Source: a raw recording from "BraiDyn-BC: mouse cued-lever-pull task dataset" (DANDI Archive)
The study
25 water-restricted, head-fixed mice were trained over 15 sessions to pull a lever with the right forelimb within 1 s of a tone and hold it for a water drop, while the dorsal cortex was imaged. Rest and sensory stimulation under anaesthesia were also recorded. The collection was made to relate cortex-wide activity to movement and to behavioural change during learning.

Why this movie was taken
It is one excerpt of many, not chosen for its content: training day 8, awake female VGluT1-Cre::Ai162 mouse VG1-GC#87, 101 days old. GCaMP6s in excitatory neurons is imaged through the intact skull and reports population calcium, not single cells. Left panel: blue-excited fluorescence, fixed contrast. Right panel: blue minus violet dF/F, brighter = more active, -8.5% (black) to +23.2% (white), against each pixel's 25th percentile in this clip; some blood-flow signal remains on vessels. Olfactory bulbs at top, visual cortex at bottom, left hemisphere on the left. 199 frames over 59.4 s, each averaging 9 raw frames (about 0.3 s). Scale not recorded. Tones with successful pulls: 3.9, 10.8, 28.4 s (water 4.1, 11.1, 28.7 s); missed tone: 38.1 s. Pulls and licks also occur at other times.

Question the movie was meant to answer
Does activity across the dorsal cortex change around tones, lever pulls, licking and water, and if so where and when?

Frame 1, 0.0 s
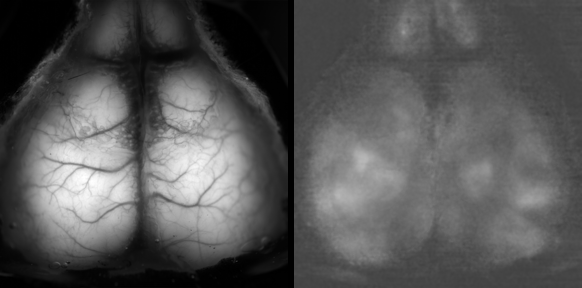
The dorsal cortex of an awake mouse lies under intact skull: frontal and motor areas behind the olfactory bulbs, somatosensory cortex for limbs, trunk and whiskers in the middle and to the sides, retrosplenial cortex along the midline and visual cortex at the back. Excitatory neurons carry GCaMP6s, which brightens when spiking lets calcium in. Each pixel pools many cell bodies, dendrites and axons, and the sensor decays over roughly a second, so brief bursts appear smoothed. In the task, sound must be turned into a right-forelimb pull, a movement largely controlled by the left motor cortex, while both hemispheres usually engage during licking and reward. The experiment asks where and when that activity appears.

The cortex is already active, almost 4 s before the first tone. Excitatory populations are raised by about 10–12% across left parietal-somatosensory cortex, with a compact focus probably in limb cortex, while the right hemisphere shows separate medial and lateral somatosensory patches and some posterior, probably visual, activity. Frontal cortex and the midline are only slightly raised (about 3–6%). This patchy, left-weighted pattern suggests ongoing limb, body or whisker sensation. The behaviour record holds an isolated lick contact but no lever pull at this moment, so posture or another movement, or spontaneous cortical activity, could produce it, and one frame cannot separate them.

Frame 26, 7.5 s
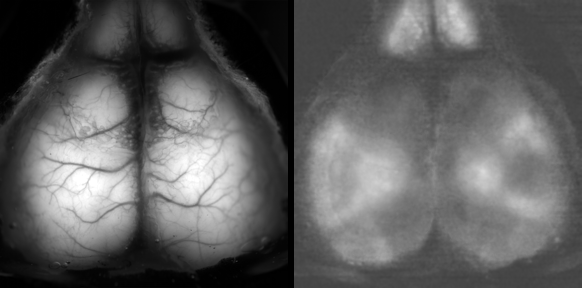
The cortex runs a full sequence around the first rewarded trial: quiet, a frontal ramp, a brain-wide burst with the pull, then sustained somatosensory activity. The early patches had faded almost everywhere by 2.4 s. From 3.0 s excitatory populations in both frontal motor areas climbed, reaching about 8–11% by 3.6 s together with right lateral somatosensory cortex, while limb-trunk and lateral visual cortex lay below baseline. This starts before the 3.9 s tone and before the first recorded lick of the bout at 3.8 s, so the tone did not start it; anticipation or movement preparation is likely. Its bilateral form favours a shared state or orofacial movement over right-forelimb control alone.

With the tone, pull, licks and water arriving within about 0.3 s, far-lateral and retrosplenial cortex joined at 3.9 s, and by 4.2–4.5 s nearly all of both hemispheres was active, limb cortex most strongly. The sinus along the midline flared with this burst, probably residual blood signal. By 5.1 s frontal cortex was nearing baseline, and activity stayed in limb-trunk areas and a lateral ring around a dimmer zone on both sides, strong again at 7.5 s. It probably carries body and face feedback from pulling and licking, recorded until 6.6–7.0 s. The olfactory bulbs climbed from below baseline to about 13%, perhaps with sniffing.

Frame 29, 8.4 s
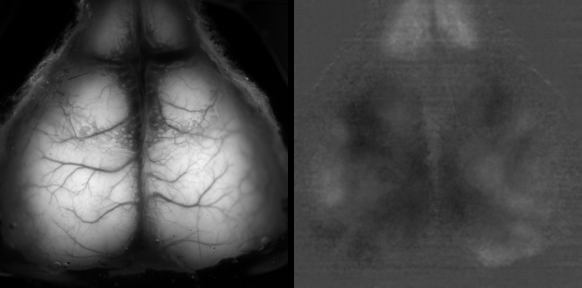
Excitatory activity collapses across the dorsal cortex between trials, over 3 s after water, more than 1 s after recorded pulling and licking stopped (6.6–7.0 s) and well before the 10.8 s tone, so neither cue nor reward directly times it. At 7.8 s left somatosensory cortex was already dimming, while right posterior-lateral and visual cortex brightened slightly. By 8.1 s both hemispheres were falling, with retrosplenial and medial posterior cortex dipping first. Now most areas lie at or below baseline, lowest in left frontal-to-forelimb sensorimotor cortex and along the posterior midline. Weak activity persists in right visual and lateral somatosensory cortex and in the fading olfactory bulbs.

This drop is fast for GCaMP6s, so firing probably fell sharply and nearly together, perhaps as body movement, whisking or sniffing that outlasted the pull ended, or as arousal shifted. The uncorrected fluorescence falls too, and the estimated blood absorption, which follows cortical activity by about 0.6 s, is easing rather than growing, so delayed blood inflow does not explain the dip. Zero is only each pixel's 25th percentile, so values below it do not prove active inhibition.

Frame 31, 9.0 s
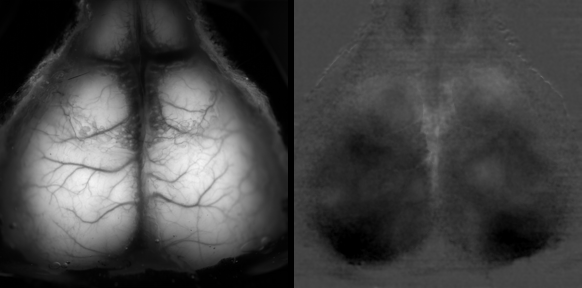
The quiet phase deepens, and its lowest point shifts backward across both hemispheres. At 8.7 s excitatory activity was lowest in frontal-to-forelimb sensorimotor cortex on both sides; by 9.0 s that region has partly recovered, while left and right visual cortex have sunk furthest. Right visual cortex, weakly active at 8.4 s, has reversed within 0.6 s. The olfactory bulbs have dropped from above to just below baseline, which would fit an end to sniffing, though breathing is not shown.

Anterior frontal cortex now rises slightly on both sides, and a small patch in right medial somatosensory cortex, probably limb or trunk, stands out again. Frontal up with posterior down resembles 3.6 s, but the next tone is still 1.8 s away. Lick contacts without a lever pull begin at 9.1 s, within this frame's averaging window, so the frontal rise probably belongs to the start of licking rather than to a cue. Visual cortex dims in the uncorrected fluorescence as well, so reduced firing contributes; the blood-flow subtraction makes that dip look about twice as deep.

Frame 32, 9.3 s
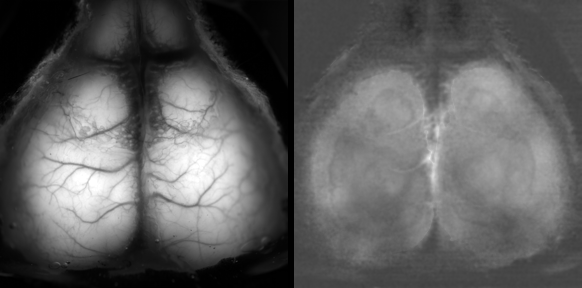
The quiet phase ends abruptly: excitatory populations across both hemispheres switch on together, about 1.5 s before the next tone and within about 0.2 s of the first lick contacts recorded at 9.1–9.4 s. Within one 0.3 s frame, frontal motor, limb, lateral somatosensory and retrosplenial cortex all rise above baseline. Visual cortex, the lowest region at 9.0 s, recovers to slightly above baseline. Frontal and far-lateral cortex lead, while parts of parietal and medial visual cortex lag, so the earlier front-to-back difference persists in weaker form.

GCaMP6s rises fast enough to follow a synchronous burst of firing, and the uncorrected fluorescence jumps equally, so neurons probably drive most of this rise. No lever pull is recorded here, so licking with a surge of arousal can engage almost the whole dorsal cortex without a forelimb pull, as the near symmetry also suggests. The olfactory bulbs stay just below baseline, which argues against a uniform brightening of the image. The sinus and its bridging veins brighten sharply, probably from residual blood signal or slight brain movement.

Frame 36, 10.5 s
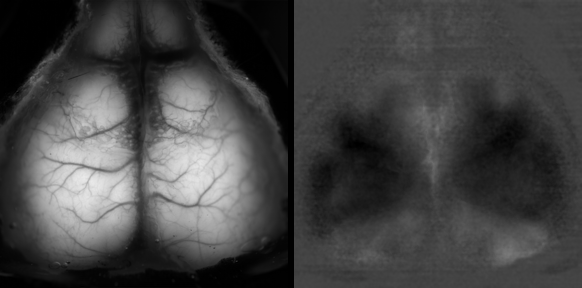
The brain-wide burst moves backward and then ends in deep quiet, all after the short lick bout (9.1–9.4 s) and before the 10.8 s tone. At 9.6 s excitatory populations were still raised in most areas as visual cortex caught up. By 9.9 s left and right visual cortex peaked while frontal and somatosensory activity was already fading. Sensorimotor cortex fell below baseline by 10.2 s and now sits far below it on both sides. Visual activity has waned too, remaining clearest on the right.

This order fits a front-to-back wave of excitation following licking or arousal, although an eye movement or light change could drive visual cortex separately. Reduced firing and calcium clearance probably explain the sensorimotor drop. Parietal cortex also dims in the raw fluorescence, and estimated blood absorption is not increased there, so blood inflow is an unlikely cause. Medial frontal cortex is spared, possibly helped by residual sinus signal, and the olfactory bulbs recover slightly above baseline. Sensorimotor cortex is thus suppressed 0.3 s before the tone.

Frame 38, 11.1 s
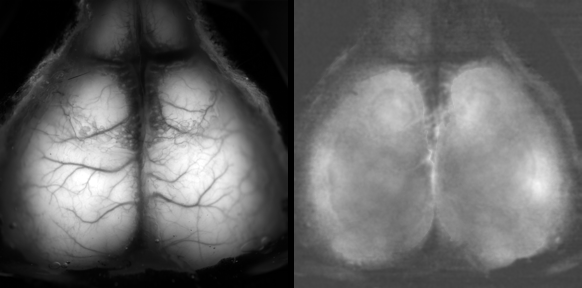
The cortex leaves its quiet state around the 10.8 s tone and is active almost everywhere by water delivery at 11.1 s. In the 10.8 s frame excitatory populations rise first in frontal motor cortex on both sides, in a compact far-lateral focus in each hemisphere and in posterior visual cortex, while limb and parietal cortex remain low. By 11.1 s those lagging areas have filled in, and activity is strongest in medial frontal cortex and the right lateral focus.

The order would fit sound and movement preparation followed by sensory feedback from the successful pull. The lateral foci may be auditory or whisker-related somatosensory cortex; position alone cannot decide. The rise began too early for water to have started it, but 0.3 s averaging cannot separate tone response, anticipation and pull. No left motor dominance marks the right-forelimb command, so shared arousal or orofacial movement probably contributes. The olfactory bulbs dip, then recover, arguing against uniform brightening.

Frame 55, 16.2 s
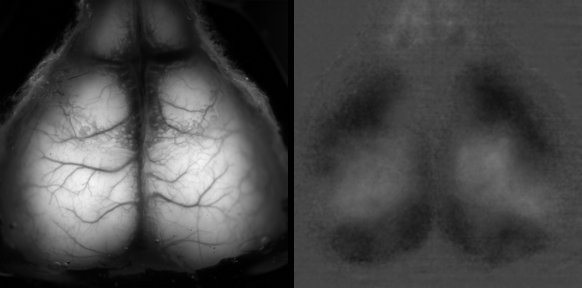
After the reward, excitatory activity moves from frontal cortex into paired medial somatosensory areas, probably hindlimb and trunk cortex, as it did after the first trial. By 12.0 s, 0.9 s after water, frontal activity has fallen and these foci are strong on both sides (about 21%). They drop by about half at 13.2–13.5 s, just after recorded pulling and licking stop at 13.0 s, then surge again to 21–23% by 14.4–15.0 s and stay high at 15.3 s, when the right peak has shifted forward and outward, toward forelimb cortex. Renewed activity, rather than slow sensor decay, is needed to explain the surge. Lever and lick contacts are nearly absent then, apart from a brief one at 15.0–15.1 s, but load-sensor body movement stays at about 1.6 times average, so postural or limb feedback is likelier than drinking itself. A dimmer lateral patch on each side, probably barrel cortex, suggests body input outweighs whisker input.

The olfactory bulbs peak around 14.1 s and fade before the cortex, so separate drive, perhaps sniffing, is likely.

By 16.2 s activity has collapsed, with lateral frontal-sensorimotor and visual cortex far below baseline and limb-parietal cortex only faintly raised. Collapse came 4–5 s after water in both trials, but the main bout of licking and pulling had ended about 3 s earlier here and only about 1.4 s earlier in the first trial, so its end does not time the drop well; an end to body movement may fit better.

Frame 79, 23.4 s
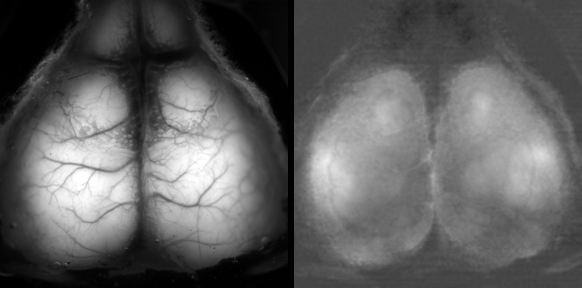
The cortex repeats much of its trial sequence with no tone or water, around self-timed pulls and licks recorded at 17.9 and 19.2–19.8 s. From 16.8 s excitatory populations rise in both frontal motor areas, about 1 s before the first contact, while left limb-parietal cortex dips at 17.4 s; with the contact, at 18.0 s, most of the cortex is briefly active. By 18.6 s activity is concentrated in visual cortex, and at 19.5–20.1 s, with the second bout, it spreads widely, with sharp paired foci in medial somatosensory cortex, probably hindlimb and trunk. Only these foci persist, faintly, at 21.0 s, just after the olfactory bulbs peak, again suggesting body feedback and perhaps sniffing.

By 22.2–22.5 s nearly the whole cortex is at its lowest so far, over 2 s after that bout and 11 s after water, so such collapses need not follow reward. Frontal and left far-lateral cortex recover first at 22.8 s, and by 23.4 s both hemispheres surge, most strongly far laterally and in paired frontal foci, as new pulls and licks begin at 23.2 s. Frontal activity thus slightly leads the movement, which points to preparation or rising arousal. Far-lateral activity without a tone weakens a purely auditory reading of the 10.8–11.1 s foci.

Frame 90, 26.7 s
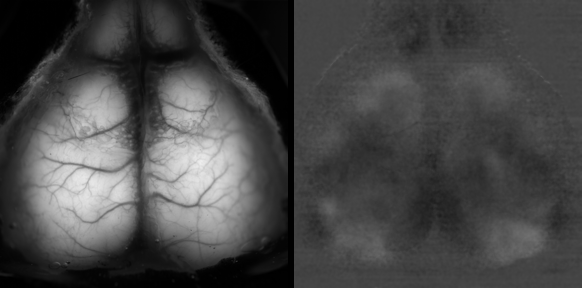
The burst again settles into body-related somatosensory cortex and then collapses, with no scheduled tone or water. Self-timed pulling and licking are recorded until 24.6 s and load-sensor body movement is about 1.6 times average, which strengthens the case that this sequence is movement driven. By 24.0 s the paired frontal foci have faded, while excitatory populations rise in limb-trunk, parietal and visual cortex. By 25.2–25.5 s, after the last pull, activity concentrates in somatosensory cortex, stronger on the left, and wraps around a dim lateral zone in each hemisphere, clear first on the right. That zone is probably barrel cortex, so limb, trunk and perhaps face input may outweigh whisker input; local blood inflow could also deepen the gap.

The olfactory bulbs rise late, peaking at 25.2–25.5 s, probably with sniffing. Here they fall with the cortex rather than before it, so their timing is only loosely coupled. By 26.1 s a compact left posterior-lateral focus outlasts the fading. At 26.7 s somatosensory and retrosplenial cortex lie below baseline, with weak frontal and visual activity remaining.

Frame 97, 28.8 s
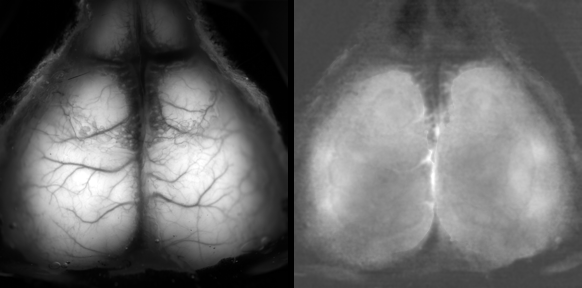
The cortex enters this rewarded trial with frontal and far-lateral areas already active, then recruits limb cortex as the pull begins. From 27.0 s excitatory populations rise in frontal motor cortex on both sides while limb-parietal cortex sinks, reaching its low at 27.3 s. This precedes the 28.4 s tone by over a second, and no pull or lick is recorded between 24.6 and 28.5 s, with little body movement, so anticipation or movement preparation is the likelier cause.

By 27.9 s frontal activity has reached 11–14% and both far-lateral areas have switched on, the right from below baseline. That is half a second before the tone, so sound did not start them; whisking or pull preparation could. Both strengthen further at 28.5 s, around the tone and the first pull and lick contacts.

At 28.8 s, just after water, limb-parietal and visual cortex fill in while frontal activity stays high, probably with pull or body feedback; reward is too recent to explain it alone. Visual cortex led at 10.8 s but lags here, so its timing is not fixed to the trial. The olfactory bulbs stay at or below baseline.

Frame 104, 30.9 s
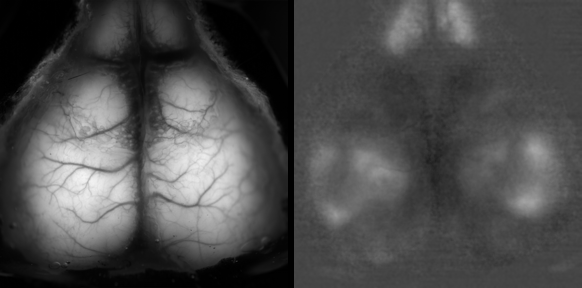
The cortex now shows its strongest left-right difference during a pull: at 29.1 s, 0.6 s into a recorded bout of pulling and licking (28.5–31.0 s), a compact focus in left cortex reaches about 23% against 13% at the matching site on the right, and the left lead lasts until about 30.6 s. Its place, in front of and lateral to the hindlimb-trunk area, suggests forelimb somatosensory or adjoining motor cortex, contralateral to the right-forelimb pull. It appears after broad frontal and lateral activation, so feedback from pulling, holding or releasing the lever is likelier than the initiating command. It is not a dependable pull signal, though: a similar left focus was present in the opening second with no pull recorded, and the bouts starting at 3.9, 11.0 and 23.2 s gave little asymmetry.

By 29.4–30.0 s excitatory activity spreads to paired medial foci, probably hindlimb and trunk, while frontal cortex falls toward baseline and the olfactory bulbs switch from low to high, perhaps with sniffing. The medial foci then fade, faster on the right. By 30.9 s activity of similar strength remains in two right lateral patches flanking a dimmer zone and in left limb and posterior-lateral patches, perhaps face or whisker-related cortex while licking continues.

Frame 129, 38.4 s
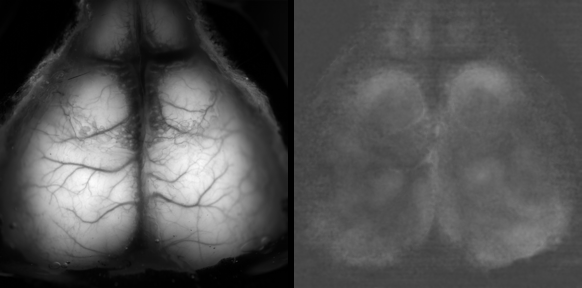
The cortex meets the missed 38.1 s tone in the middle of a burst that began before the sound and soon fades. Excitatory activity first falls in frontal and far-lateral cortex, leaving the medial hindlimb-trunk foci at 32.1 s, then, after a brief partial rebound, nearly everywhere by 33.3 s. This is a third collapse 4–5 s after water, about 2 s after licking stopped, though the 22.2 s collapse shows reward is not required. At 33.9–34.5 s a brain-wide burst accompanies an uncued bout of pulls and licks (33.8–34.9 s).

By 34.8 s it has narrowed to paired limb-trunk areas as the olfactory bulbs surge, and by 36.0 s activity is broader, again sparing probable barrel cortex, with raised body movement but no lever or lick contacts. Most of this is gone by 37.2 s.

At 37.8 s, just before the tone, both frontal motor areas jump to about 10% and far-lateral cortex begins to join, right side first, much as before the 28.4 s tone; by 38.1 s most of the cortex is raised. Yet no lick or pull is recorded, and at 38.4 s only anterior frontal and visual cortex stay modestly raised, visual more on the right. Because the far-lateral rise began before the sound, a purely auditory reading weakens further. Preparation that came early or was abandoned may relate to the miss, but one trial cannot show cause.

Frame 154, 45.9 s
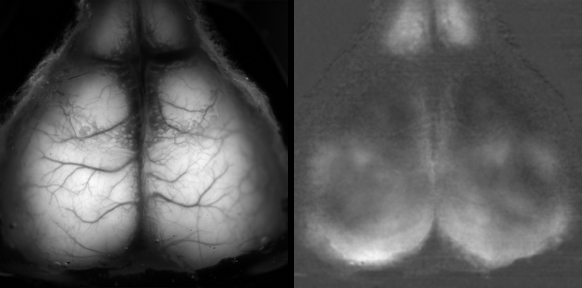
The cortex repeats its cycle despite the miss, now around late and self-timed movements, so neither a rewarded pull nor water is needed. At 39.0 s visual cortex, strongest on the right, was active while limb and lateral sensorimotor cortex sank. By 39.6 s, 1.5 s after the tone, excitatory populations have risen almost everywhere, strongest in paired frontal and far-lateral foci, as a pull (39.4–40.2 s) and licks are recorded, too late to earn water. At 40.8 s frontal activity has faded, leaving paired limb-trunk areas, stronger on the left, as the olfactory bulbs surge, probably with body feedback and sniffing.

By 42.0–42.3 s both hemispheres collapse, deepest in lateral frontal-sensorimotor cortex, while retrosplenial cortex stays slightly raised. No water was given, so drinking is not required for such a drop.

A second brain-wide burst at 42.6–43.2 s coincides with a brief pull and renewed licking from 42.7 s, and it has collapsed again by 43.8 s. Somatosensory and far-lateral cortex then reactivate by 44.7–45.0 s, during another pull (44.2–45.1 s), with a strong left focus in probable forelimb cortex, while right visual cortex stays low. At 45.9 s visual cortex dominates on both sides, brightest on the left, as the bulbs rise again. A state change, eye movement or changed visual input could drive it.

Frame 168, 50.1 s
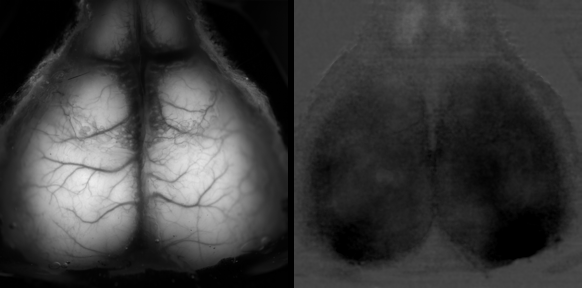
Visual cortex breaks away from sensorimotor cortex while the mouse is nearly still. By 46.5 s excitatory activity is intense in visual areas on both sides and raised in retrosplenial cortex, while frontal-sensorimotor cortex sinks far below baseline and the olfactory bulbs fall. No lick or pull is recorded between 45.4 and 47.4 s, and load-sensor body movement is the lowest so far. Visual cortex stays high at 47.1–47.4 s, when frontal and far-lateral areas have reactivated around still-low limb-parietal cortex, just before and with a pull at 47.4 s. Its persistence through both states weakens a single backward-moving wave and favours partly separate drive, perhaps eye movement, changed visual input or arousal.

Visual activity then fades, and nearly all cortex is at or below baseline by 48.6 s. Frontal and lateral sensorimotor cortex surge at 49.2 s with another brief pull, a left band reaching medial limb-trunk cortex, while visual cortex barely joins. By 50.1 s both hemispheres collapse again, deepest in lateral visual cortex, especially on the right. Two collapses 1.5 s apart, both within a licking bout (47.5–50.3 s), are faster than the earlier several-second cycles, so no fixed rhythm governs them and licking alone does not keep the cortex active. The visual dip appears in the uncorrected fluorescence without extra estimated blood absorption, so reduced firing is the likelier cause.

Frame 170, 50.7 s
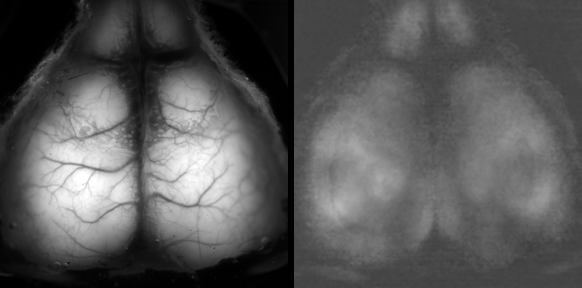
The cortex rebounds from collapse within 0.3 s, with no scheduled tone or water, as a brief lever pull is recorded at 50.3 s at the end of a licking bout. A movement-linked burst of synchronous excitatory firing is likely; blood flow rarely changes this quickly. By 50.4 s a compact posterior-lateral focus leads in each hemisphere, stronger on the left, while frontal motor and retrosplenial cortex rise moderately. Visual cortex is still below baseline and right limb-parietal cortex lags, which argues against uniform brightening. The foci could lie in posterior barrel, auditory or neighbouring association cortex; whisking or self-made sound might drive them, but neither was recorded.

By 50.7 s activity has spread through somatosensory cortex, with a left medial limb-trunk focus, and again rings a dim lateral zone on both sides, probably part of barrel cortex. Visual cortex only recovers to slightly above baseline. The olfactory bulbs, slightly raised during the collapse, climb further, perhaps with sniffing, so their drive is partly separate. The pull and licking, with arousal, are the likeliest cause.

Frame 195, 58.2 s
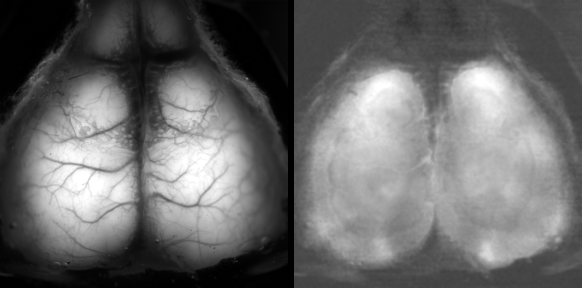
The cortex goes through two more movement-linked bursts with no scheduled tone or water. Activity is weak from about 51.3 to 52.5 s, then excitatory populations rise across both hemispheres by 52.8–53.1 s, strongest in limb-trunk cortex, as a bout of pulls and licks starts at 52.5 s. By 54.6 s anterior-lateral bands, probably face or mouth somatosensory cortex, join on both sides as the olfactory bulbs surge, which would fit orofacial movement with sniffing.

By 55.8 s limb, parietal, posterior-lateral and visual areas are strong while frontal cortex stays near baseline. This long plateau coincides with the largest body movement so far, about 2.6 times average at 54–56 s, so body feedback probably sustains it. At 57.0 s left lateral sensorimotor cortex lies far below baseline, the right less so, while visual cortex stays bright on both sides.

Frontal cortex then climbs alone, to about 8–16% at 57.3 s and about 20% in its anterior part by 57.9 s, before the licks at 58.0 s and pull at 58.2 s, which suggests preparation. By 58.2 s both hemispheres are strongly active, with visual foci persisting. The bulbs are now about at baseline, repeating their frequent opposition to frontal cortex. The sinus and a bridging vein switch from dark to bright, so residual blood signal may inflate this swing, though not its regional pattern.

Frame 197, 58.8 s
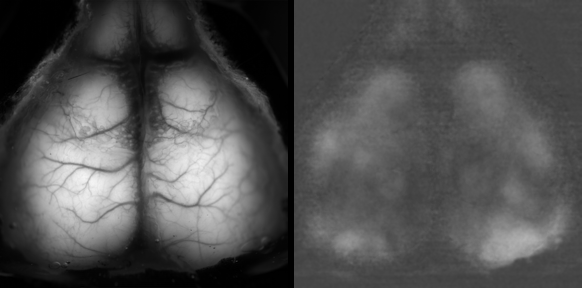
The brain-wide burst subsides within 0.6 s, as the recorded licks (58.0–58.4 s) and brief pull (58.2 s) end, but leaves separate regional activity behind. Medial motor and retrosplenial cortex fade first, clearly by 58.5 s, and by 58.8 s they lie near baseline. Excitatory populations remain raised in visual cortex, strongest on the right, with weaker frontal activity and far-lateral foci on both sides. A small left focus just medial to the lateral one may be forelimb somatosensory cortex, which would fit feedback from the pull, but its lead over the right side is slight.

Firing probably ended abruptly in most areas while visual cortex kept its own drive, as at 46.5–47.4 s, perhaps from eye movement or visual input. The drop is fast for GCaMP6s clearance, and the sinus and bridging vein fade with it, so residual blood signal may have inflated the broad part of the 58.2 s burst; the burst is equally large in the uncorrected fluorescence, however, and the brain stayed in register, so most of it was probably neural. The olfactory bulbs rise slightly as cortex falls, perhaps with sniffing.

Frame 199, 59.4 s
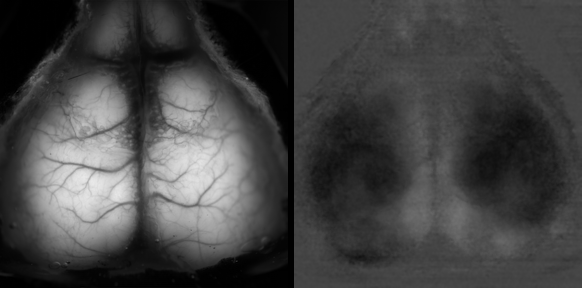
The burst ends in a full sensorimotor collapse while retrosplenial cortex switches on, about 1 s after the last recorded lick (58.4 s). Limb-parietal cortex sinks first at 59.1 s on both sides, while weak frontal and right visual activity lingers. By 59.4 s frontal activity is gone and lateral sensorimotor cortex lies far below baseline on both sides.

Excitatory populations in retrosplenial and adjoining medial posterior cortex rise modestly on both sides, from just below baseline at 59.1 s to about 4%. This is new activity, not slow sensor decay, and the sinus between them stays dark, so vessel signal alone is unlikely. Retrosplenial cortex likewise stood out during the collapses at 42.3 and 44.1 s. Visual cortex keeps only a small right focus, and its left posterior edge dips. A shift from movement-linked toward internally driven activity would fit. The lateral dips appear in the uncorrected fluorescence too, so reduced firing is the likelier cause. Such cycles accompany cued and self-timed movements alike, so timing alone cannot assign them to the task.

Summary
Excitatory neurons across the dorsal cortex link sound, movement and body sensation; GCaMP6s reports their pooled calcium, smoothed over about a second. Over 59 s the cortex kept cycling through regional patterns, and nearly every recorded bout of licks or pulls brought a brain-wide burst, cued (4.2–4.5, 11.1, 28.8 s) or not (9.3, 18.0, 23.4, 34.2, 39.6, 42.9, 49.2, 53.1, 58.2 s). Frontal cortex usually rose first, by 0.3 to over 1 s (3.0, 16.8, 27.0, 57.3 s), sometimes with far-lateral cortex. Limb cortex followed within about 0.3 s of movement onset, and paired medial areas, probably hindlimb and trunk cortex, outlasted it (12.0–15.3, 29.4–30.0, 54.6–55.8 s), tracking body movement. Widespread collapses followed (8.4, 16.2, 22.5, 33.3, 42.3, 50.1 s). Visual cortex stood apart at 46.5–47.4 s, when the mouse was nearly still, and the clip ended in sensorimotor collapse with retrosplenial activity (59.4 s). Movement with its preparation and arousal probably drives most swings, as in other mice whose cortex-wide populations follow spontaneous movement and arousal (PMC11136495). The lows also appear in uncorrected fluorescence, so delayed blood inflow is an unlikely cause.

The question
Yes for licks, pulls and body movement; not resolved for the tone or water. Bursts rise by about 10% at lick and pull onsets, far more than at shifted times. One lick bout without a pull (9.1–9.4 s) also engaged the whole cortex. In 2 s averages, limb and lateral somatosensory activity follows load-sensor movement closely (rank correlation about 0.8), frontal activity much less. Frontal activity preceded the 3.9 and 28.4 s tones, and far-lateral activity preceded the 28.4 s and missed 38.1 s tones, so sound did not start them. Before the missed tone a similar frontal burst faded without a pull, and a pull came late, at 39.4 s. A left focus in probable forelimb cortex appears in some pulls (29.1, 45.0 s) but not others, and once without a pull (0.3 s). Tone, pull, licks and water fall within a few frames, so this clip cannot separate their contributions.

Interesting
1. Frontal activity, then movement with a brain-wide burst, then body-related activity and collapse recur with or without reward. The same mouse two days earlier showed the same locking to licks and pulls, so trials seem to join an ongoing movement cycle. A different mouse had large swings during still periods, so internal state can also produce them. The locking is clear; cause is not. Align many sessions to lick, lever, load, pupil and face records, and separate licks without pulls from pulls without licks.

2. Visual cortex separates from sensorimotor cortex, staying active from 45.9 to 47.4 s while sensorimotor cortex falls and partly reactivates, during the stillest period. Eye movement, changed visual input or quiet arousal could drive it. I am fairly sure of the separation, not the source. Track the eyes and repeat in darkness.

3. The olfactory bulbs rise with limb cortex, about 0.3 s later on average, and so often as frontal cortex falls (29.4–30.0, 40.8, 54.6 s). This might reflect sniffing that accompanies body movement, or blood flow. I am moderately sure of the pattern and unsure of its cause. Record breathing with a nasal thermistor, and compare bulb signals with and without clean-air or odour changes.

